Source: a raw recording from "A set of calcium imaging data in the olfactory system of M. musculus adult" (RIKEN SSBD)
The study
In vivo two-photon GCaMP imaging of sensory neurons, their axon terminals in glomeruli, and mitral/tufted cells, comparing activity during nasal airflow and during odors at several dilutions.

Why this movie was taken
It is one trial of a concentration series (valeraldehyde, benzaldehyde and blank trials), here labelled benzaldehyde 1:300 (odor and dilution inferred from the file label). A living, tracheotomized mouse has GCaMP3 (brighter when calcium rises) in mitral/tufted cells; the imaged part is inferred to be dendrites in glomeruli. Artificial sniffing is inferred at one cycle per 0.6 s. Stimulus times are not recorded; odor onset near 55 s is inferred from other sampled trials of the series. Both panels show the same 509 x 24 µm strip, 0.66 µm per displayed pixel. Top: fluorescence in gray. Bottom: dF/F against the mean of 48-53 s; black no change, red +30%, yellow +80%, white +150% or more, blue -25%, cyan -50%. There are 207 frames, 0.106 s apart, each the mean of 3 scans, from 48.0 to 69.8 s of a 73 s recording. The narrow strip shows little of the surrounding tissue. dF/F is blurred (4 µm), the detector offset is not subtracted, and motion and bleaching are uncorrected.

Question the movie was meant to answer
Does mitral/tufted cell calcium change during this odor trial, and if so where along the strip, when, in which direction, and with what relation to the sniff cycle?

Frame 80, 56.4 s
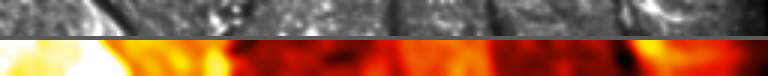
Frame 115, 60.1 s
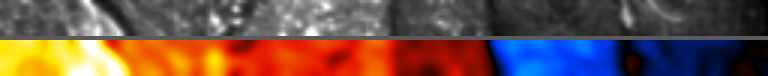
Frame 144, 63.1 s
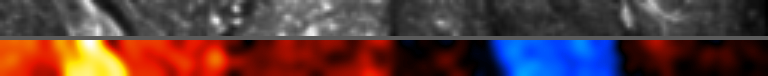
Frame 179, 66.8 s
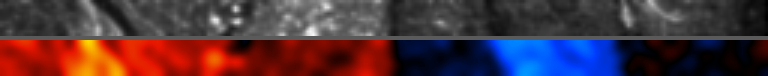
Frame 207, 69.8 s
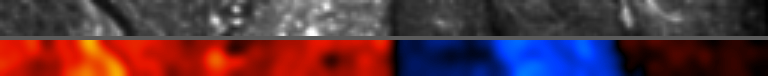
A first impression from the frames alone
A territory without visible airflow rhythm becomes sniff-locked and stays so about 8 s after probable odor end. Seen: the kymograph is nearly unmodulated before 55 s but shows regular bands at about the 0.6 s sniff period from about 64 s to the end, while the mean falls. The notes place this swing about half a cycle behind the bright unit. Residual odor in the nose could be resampled at each sniff, or the odor could have left the sensory neurons or tufts more excitable, so that airflow alone now drives them. The second possibility, an after-effect that recruits airflow sensitivity, would be unusual. Early bands are partly hidden by display saturation, so when the swing begins is uncertain.

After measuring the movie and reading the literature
Odor-driven glomerulus keeps pulsing after odor ends
In one trial, a patch of the mouse olfactory bulb that barely pulses with each sniff starts pulsing when strong benzaldehyde arrives and still pulses about 8 seconds after the odor probably stops; lingering odor is the likelier cause, but a new sensitivity to plain air was not ruled out.

The claim to test is that an odor turned a glomerulus without airflow rhythm into one that follows plain air. The decisive tests, an odor trace, a sniff stop and repeat trials, do not exist here. The cause is therefore unproven.

What is seen is firm but narrow: one territory, one trial. At the kymograph line the sniff-frequency swing rises from 0.0042 before odor to 0.0346 in the last 4 s, with control-frequency levels of 0.0015 and 0.0061. Of 36 columns left of the gap, 34 show a more than threefold rise. The swing stops at the gap and opposes the neighbour (correlation -0.93). Motion is negligible, and three-scan averaging leaves 5.7 samples per sniff. The inferred odor window is 55.2-61.3 s.

Two parts of the first reading fail. The swing starts with the odor, not at 64 s; clipping hid it. It lapses near 61.8 s and returns at 62.4 s. The baseline has a weak swing at the neighbour's phase, consistent with leak.

The same place did not repeat this in 0 of 4 other movies. Across all territories, a late acquired swing occurs in 5 of 28 odor territory-trials and 0 of 7 in the blank.

I favour continued odor drive, at about 65%. At the line, the late phase is 41 degrees from the odor phase and 139 from the pre-odor phase, and all 5 acquired cases keep a raised mean. The rhythm is lost by 66 s after the weaker dose. 

Several measurements oppose this. Late phase is within 50 degrees of odor phase in only 3 of 5 cases; in valeraldehyde 1:100 it is 146 and 158 degrees away. The 41-degree gap at the line exceeds its error. The line's late level exceeds its own 1:8100 response while its neighbour's does not, and region E, excited by 1:8100, is silent after 1:300. The swing does not shrink as the mean falls. Region D is back near its pre-odor phase. Uneven adaptation could reconcile these, but was not tested. 

Priming of airflow sensitivity keeps about 18-20%, lateral inhibition about 10%. In the blank the bright unit's own rhythm changes during the odor window, so even 'plain air' is uncertain.

The nearest opened paper, PMC13066794, already shows mitral/tufted glomerular activity lasting many seconds after odor. What is left is a sniff-locked example in a territory with little baseline rhythm. The presumed source, Iwata et al. 2017, could not be read.

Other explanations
1. After-effect that makes plain airflow effective: about 20%. For: swing constant or growing as the mean falls; D is already back at its airflow phase; 2 of 5 acquired late rhythms do not have the odor phase. Against: mean raised in 5 of 5; phase in A2 nearer odor than baseline; dose dependence. A raised mean could itself be the after-effect, and airflow and odor phase may coincide, so not excluded. 
2. Rhythmic lateral inhibition from the bright unit on tonic calcium: about 10%. For: correlation with the neighbour -0.93, and the two valeraldehyde cases are not odor-phase. Against: A2 phase relative to the bright unit is -168 deg in benzaldehyde 1:300 but +44 and +73 deg in valeraldehyde. Not tested by blocking inhibition. 
3. Motion, bleaching, clipping, averaging or leak as cause of the post-odor swing: about 5%. Against: checks. Clipping did produce the apparent late onset; leak probably explains the weak baseline swing.

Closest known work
Nearest opened: PMC13066794 (passages). Same: mouse mitral/tufted glomerular GCaMP, activity outlasting odor, odor decodable across the 50 s inter-trial interval. Differs: awake mice, inverted OFF responses, no sniff-phase analysis of post-odor activity in the passages read. Left as new: only a description, in one trial, of a territory with little baseline rhythm that carries a sniff-locked swing for at least 8 s after odor. 
PMC7378796 (passages): sniff-locking of sensory and projection neurons; passages read do not treat acquisition after odor. 
PMC7198493 (passages): OMP-lacking receptor neurons silenced by sustained depolarization; only an analogue for region E. 
PMC4672005 (passages): no post-odor rhythm in the passages; cites Patterson 2013 odor afterimage. 
PMC3578271 (passages): OFF responses in juxtaglomerular neurons. 
PMC3761593, Patterson 2013: tried, not open. 
PMC3027679: not opened, abstract opening only.

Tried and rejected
Onset at 64 s: rejected, display clipping. Motion: first script failed, rerun negligible. 'Late rhythm keeps the odor phase' as a general rule: rejected, 3 of 5. Valeraldehyde 1:100 region A as support for washing-down odor: withdrawn as evidence, since its late phase is 146 deg from its (weak) odor phase; a saturating odor phase could explain it, untested. Lateral inhibition: disfavoured, not excluded. Carry-over between trials: trial 4 refused. Detector offset unknown: percentages are lower bounds if a positive offset remains, absolute swings are unaffected. Phases between movies were not compared on the frame clock. In the 'blank', the bright unit's swing falls from 0.0491 to 0.0156 at 56.8-61.2 s while D and F keep theirs: what is switched there is unknown, so 'plain air' in this dataset is itself uncertain.

